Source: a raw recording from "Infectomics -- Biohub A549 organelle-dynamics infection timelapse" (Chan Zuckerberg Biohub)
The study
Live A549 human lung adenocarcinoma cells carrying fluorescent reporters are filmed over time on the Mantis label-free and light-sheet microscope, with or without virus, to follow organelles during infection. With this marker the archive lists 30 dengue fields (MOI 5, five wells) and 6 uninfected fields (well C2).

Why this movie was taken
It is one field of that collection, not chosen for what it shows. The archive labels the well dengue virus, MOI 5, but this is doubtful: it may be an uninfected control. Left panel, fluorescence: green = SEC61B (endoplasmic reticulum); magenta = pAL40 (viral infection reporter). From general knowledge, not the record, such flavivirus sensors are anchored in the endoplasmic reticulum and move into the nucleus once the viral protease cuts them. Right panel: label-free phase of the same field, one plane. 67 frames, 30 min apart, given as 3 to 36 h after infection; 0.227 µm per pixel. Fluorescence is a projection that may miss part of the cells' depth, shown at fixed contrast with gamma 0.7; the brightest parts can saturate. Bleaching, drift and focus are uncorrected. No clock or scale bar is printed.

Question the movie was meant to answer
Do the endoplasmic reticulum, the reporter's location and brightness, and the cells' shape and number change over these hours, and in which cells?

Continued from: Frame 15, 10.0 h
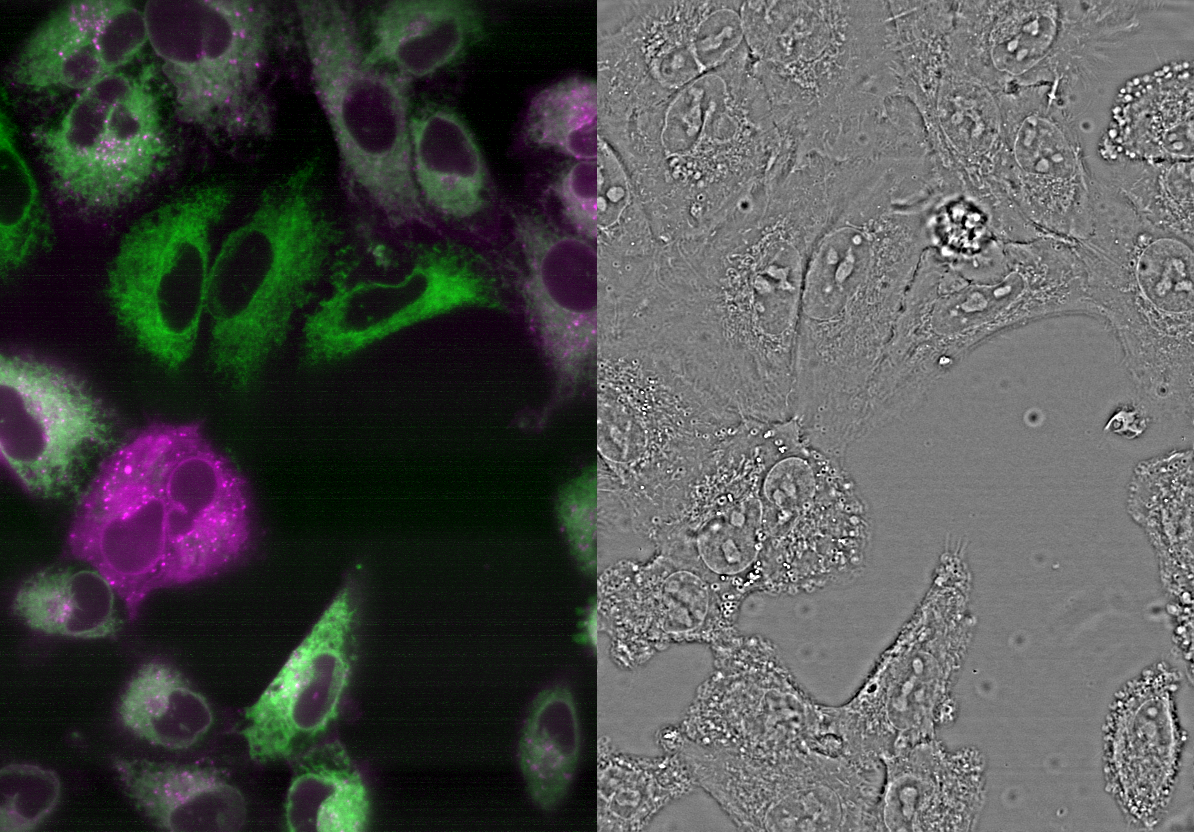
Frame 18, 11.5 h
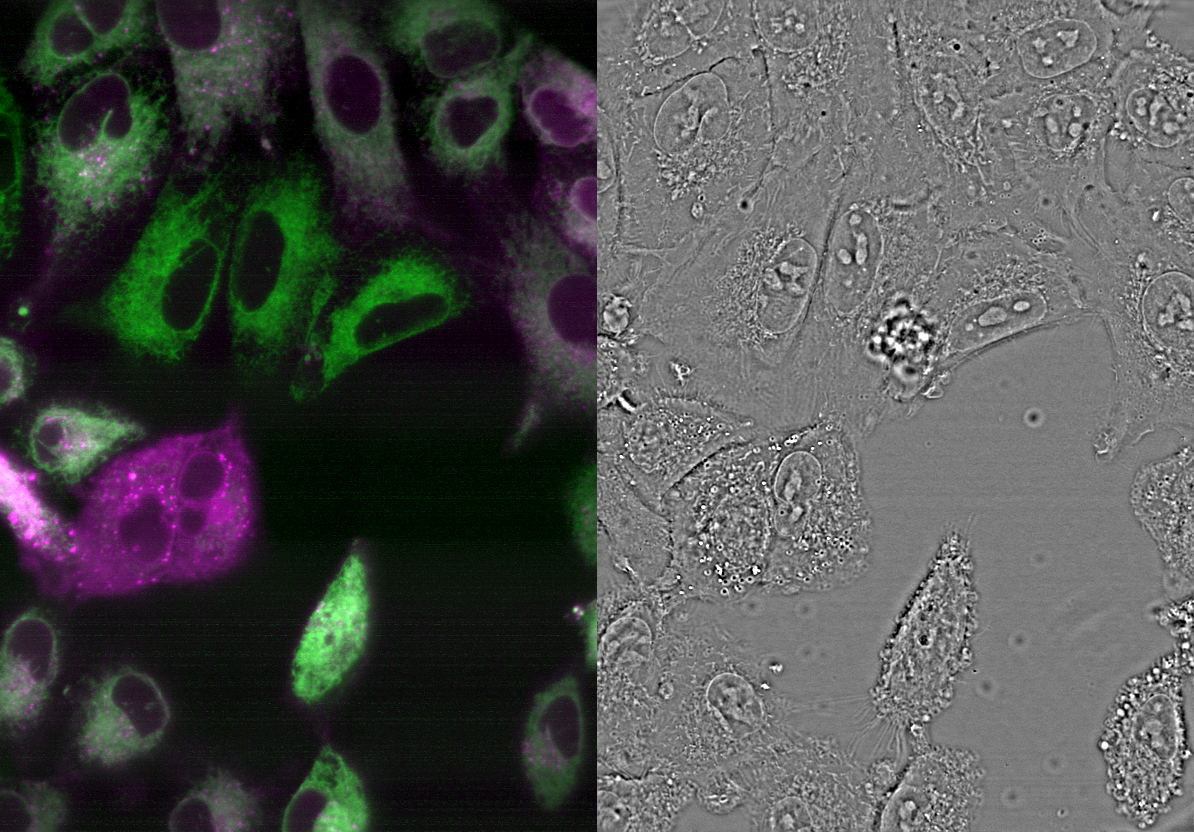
Cell cycling continues without a visible infection response. The cell beside the overloaded pair of nuclei rounds at 11.0 h, its ER drawn around an irregular clear centre and retraction fibres holding its former territory; by 11.5 h two smaller cells replace it, so it probably divided. The visible daughter's small nucleus is already rimmed by SEC61B. The SEC61B-bright spindle cell contracts, leaving fibres, then loses its nuclear shadow between 11.0 and 11.5 h. That may be mitotic entry, or ER overlying the nucleus in projection.

The overloaded "binucleate cell" may be two touching cells: a boundary lined with pAL40 puncta now runs between its nuclei. A third, small nuclear lobe rounds up. Its pAL40 dims, but the nuclei stay darker than the cytoplasm. A very pAL40-bright cell moves in beside it, which is migration, not induction.

The debris crosses the gap-margin cell, whose indented nucleus becomes oval, suggesting the debris had pressed on it. One beaded far-edge cell flattens and loses its beads, favouring reversible blebbing.

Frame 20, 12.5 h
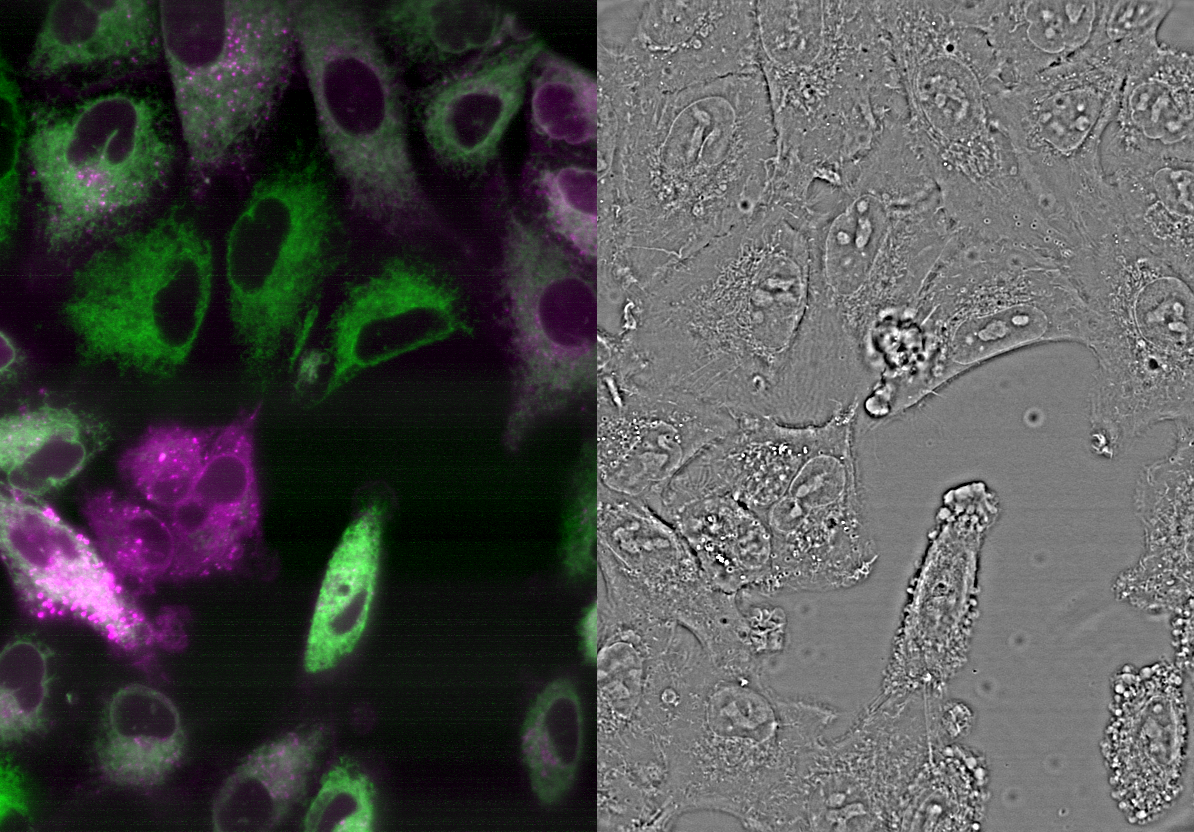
The overloaded "binucleate cell" was two touching cells, and one has now divided. By 12.0 h that cell is a sphere with curved pAL40-bearing membranes wrapped around a clear centre, as expected of mitotic ER kept away from chromosomes; by 12.5 h two daughters replace it, each with a pAL40-rimmed nucleus. Its neighbour keeps one large nucleus and a small separate-looking lobe, possibly a micronucleus. Heavy reporter expression therefore did not block division, and the new nuclei stay darker than their cytoplasm, again arguing against abundant cleaved pAL40.

The very pAL40-bright cell pushes a SEC61B-poor ruffle into the space vacated during rounding. Large pAL40 vesicles line its flanks, while its hazy nucleus remains well below the cytoplasm. The daughter beside it, from the division near 11.5 h, enlarges its nucleus, which is indented.

The SEC61B-bright spindle cell shows its nucleus again without rounding, so its earlier disappearance was probably overlying ER, not mitotic entry.

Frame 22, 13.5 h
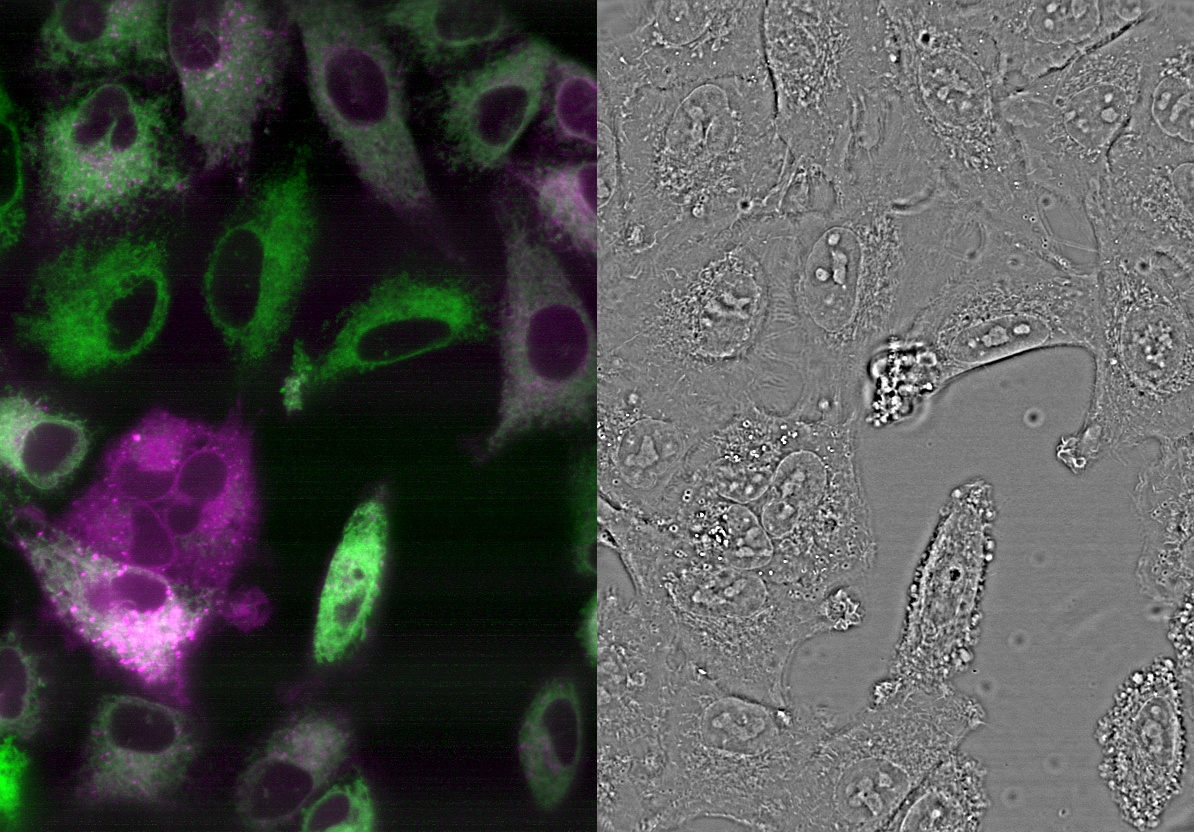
The newly divided overloaded cell is returning to interphase. Its daughters flatten and close the notch between them by 13.0 h, their nuclei enlarge, and pAL40 outlines a crowded group of three nuclei plus the neighbour's small lobe. No clear boundary remains between these cells, but overlapping margins explain that as well as fusion would. Their puncta become less prominent, perhaps as cytoplasm thins or vesicles disperse, and the nuclei still exclude most pAL40, so abundant cleavage remains unlikely.

The very pAL40-bright cell swings around and broadens. Its ruffle becomes a stalked, round-ended protrusion by 13.0 h, while pAL40 vesicles crowd one side of the nucleus; its nuclear haze stays well below the cytoplasm. The daughter from 11.5 h loses its nuclear indentation, consistent with continued nuclear expansion.

The SEC61B-bright spindle cell's nucleus fades at 13.0 h and reappears, again favouring overlying ER. The debris slides to the gap edge as a vesicle cluster, while the gap-margin cell withdraws its tail.

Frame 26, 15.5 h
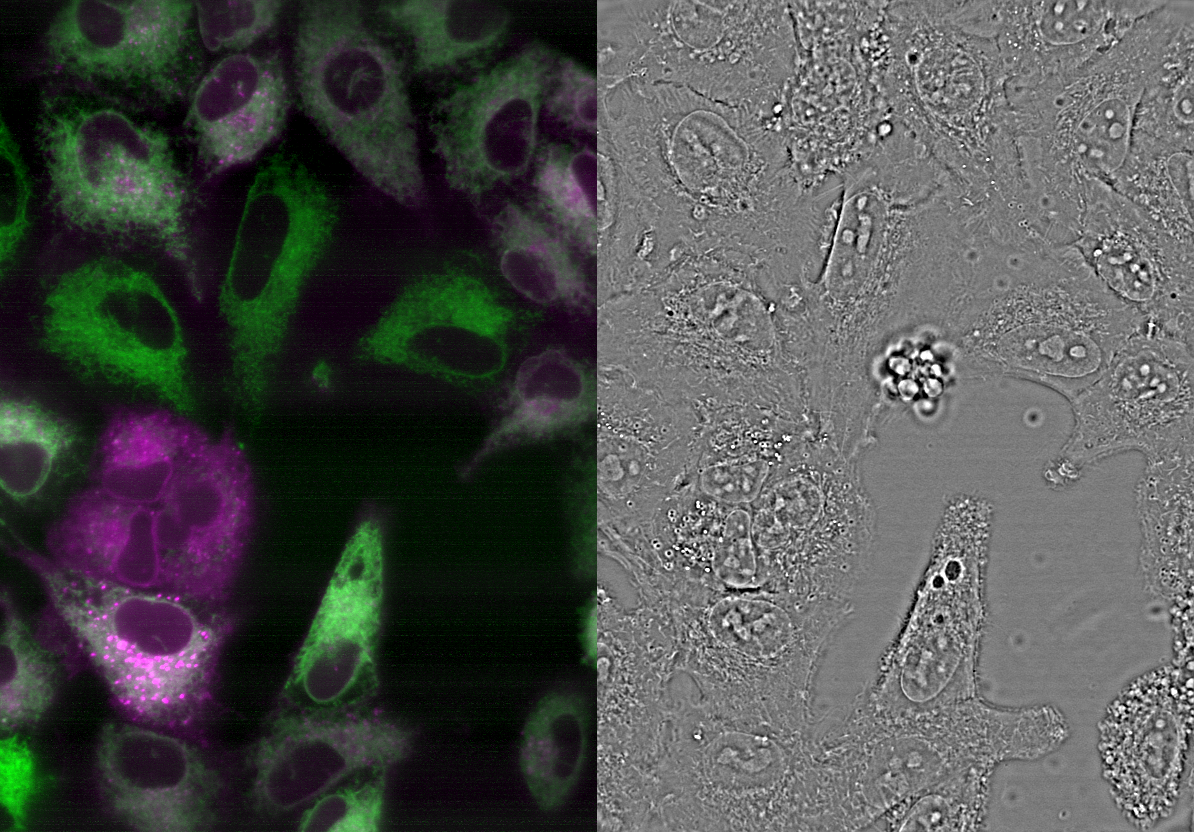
Two more A549 cells divide, so proliferation continues at 15.5 h. The elongated cell bordering the gap loses its clear nuclear outline at 14.0 h and is two rounded daughters by 14.5 h, which flatten within the next hour around SEC61B-rimmed nuclei. A pAL40-punctate cell at the far edge rounds on radiating retraction fibres at 14.5 h and is two by 15.0 h; its daughters share the puncta. All four new nuclei stay darker than their cytoplasm, again arguing against abundant cleaved reporter.

In the very pAL40-bright cell, dense perinuclear signal resolves into separate vesicles, probably as the cell thins and they disperse. Its nucleus stays dim, with a fine streak that is probably an envelope fold rather than reporter entry.

The SEC61B-bright spindle cell sheds its surface beads and flattens into a wedge, nucleus at the broad end; two ER-excluding bodies, perhaps vacuoles, sit toward its tip. The gap-margin cell broadens and draws away from the debris, which rounds into a cluster of spheres with little SEC61B, favouring a dead remnant.

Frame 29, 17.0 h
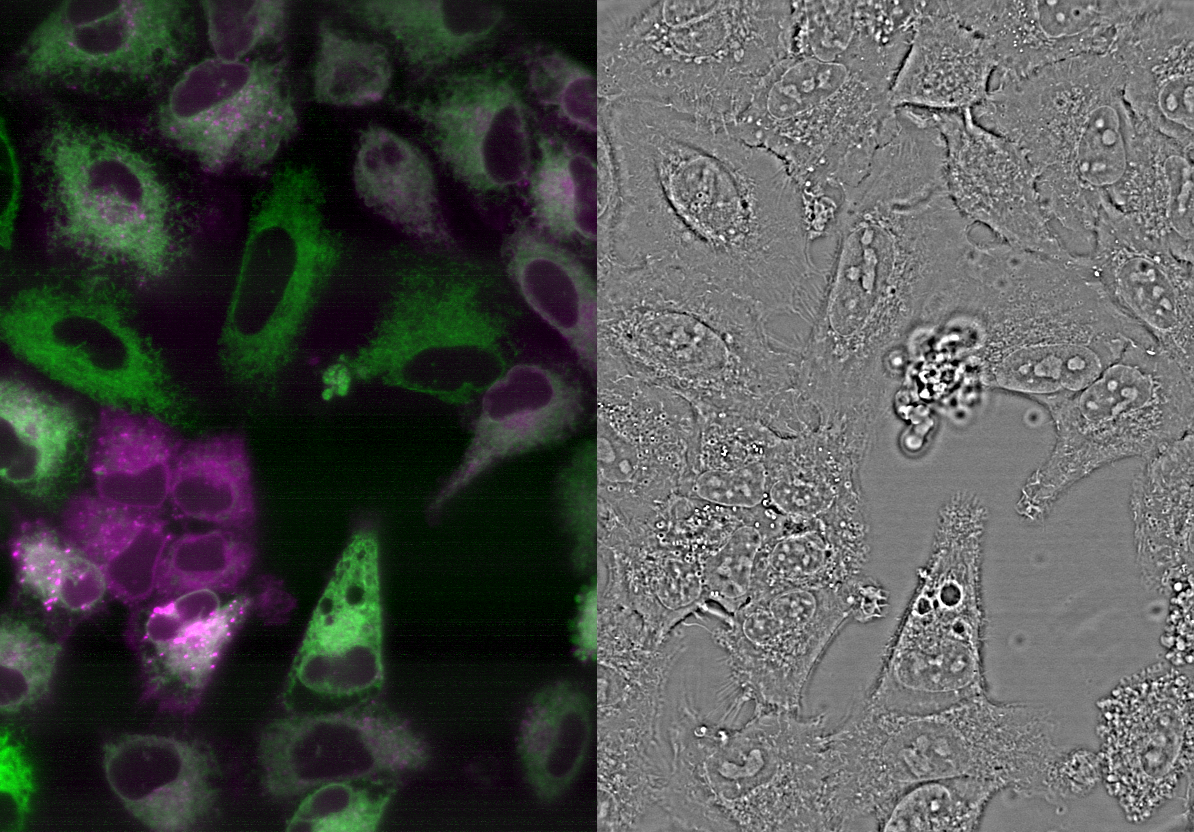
Three more cells divide, two of them among the heaviest pAL40 carriers, so reporter load still does not block the cycle. The overloaded group's undivided neighbour rounds at 16.0 h with pAL40 membranes around a clear centre and is two daughters by 16.5 h; its dividing alone favours overlapping cells over the fusion I left open. In the very pAL40-bright cell, vesicles crowd one side of the nucleus and indent it at 16.0 h, perhaps a prophase envelope pulled in at the centrosome. By 16.5 h it is a pair of blebbing bodies, and by 17.0 h two respreading cells, with puncta shared unequally. A spread cell elsewhere loses its nuclear outline, rounds around a bar-like clear centre and divides by 17.0 h.

The new nuclei remain darker than their cytoplasm, despite haze in the pAL40-bright daughters, so abundant cleavage is still unlikely.

In the SEC61B-bright wedge cell, ER-excluding bodies enlarge and multiply, probably as vacuoles swell or fuse, while its nucleus widens. The debris regains SEC61B beside the gap-margin cell, probably by shifting into focus.

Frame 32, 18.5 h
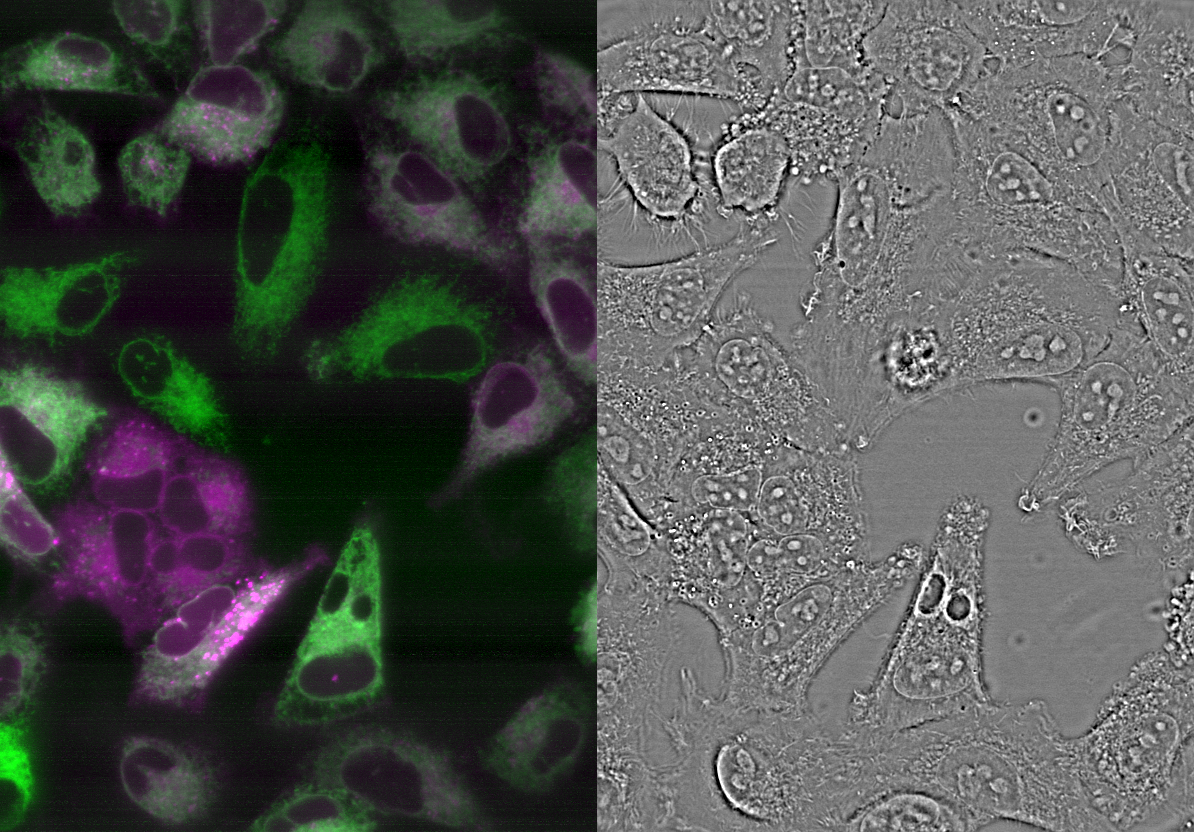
Three more cells divide, and the quickest goes from a spread interphase cell to two bodies in one half-hour step. The large SEC61B-bright cell above the overloaded group is flat with a clear nucleus at 17.5 h and two rounded cells at 18.0 h, their ER still wrapped around irregular clear spaces. By 18.5 h both have continuous SEC61B-rimmed nuclei, one with bright internal strands that are probably envelope folds left by reassembly. Another cell is caught pinching in two at 18.0 h. Its pAL40-carrying neighbour loses its nuclear outline then and is two rounded daughters by 18.5 h.

The overloaded group's newest daughters close the gap between them, and a small round nuclear body persists, perhaps an inherited micronucleus. The pAL40-bright daughters flatten around creased, hazy nuclei that stay dimmer than their vesicle-filled cytoplasm, so cleavage remains undetected.

In the wedge cell, many vacuoles become two large ones, favouring fusion. The debris compacts against the gap-margin cell as it extends along the gap, possibly being engulfed.

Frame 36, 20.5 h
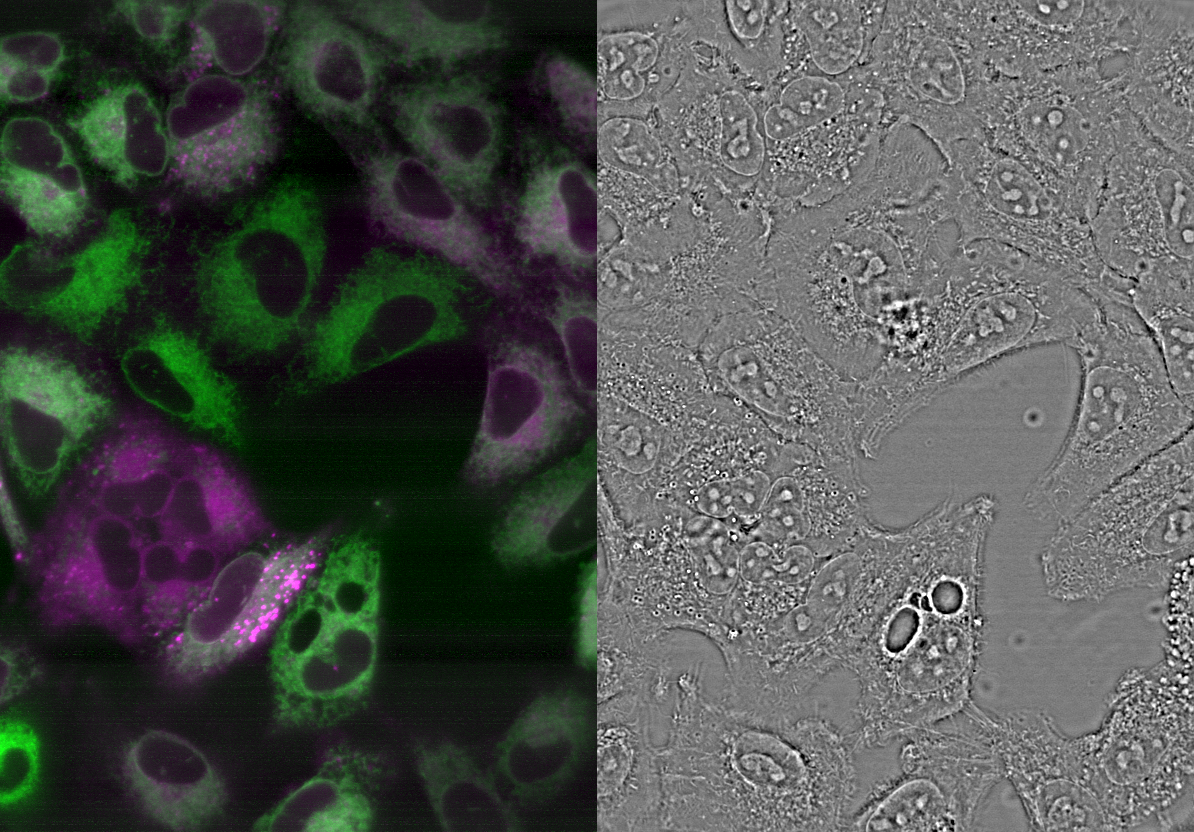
The newest daughters are rebuilding interphase nuclei through a lobed stage. The two rounded cells flatten by 19.0 h. By 19.5 h one shows several SEC61B-rimmed compartments, which become mainly one large notched nucleus by 20.5 h; its sister-like neighbour remains indented. These were probably connected lobes smoothing as the nucleus expands, though envelope fusion is possible. Lobing is not confined to new nuclei: the large SEC61B-bright cell above the gap-margin cell has a nucleus crossed by an ER ridge at 19.5 h, then only notched.

In the wedge cell, two large vacuoles persist with small ones between them. They lie closer to the nucleus, which becomes kidney-shaped at 20.5 h, so they probably press on it. The cell also broadens against the pAL40-bright daughter.

No new mitosis appears. pAL40 still leaves nuclei darker than cytoplasm, and the wedge nucleus's spot is a punctum, not diffuse entry. The debris now overlies the boundary between two cells, still distinct, so engulfment is not supported.

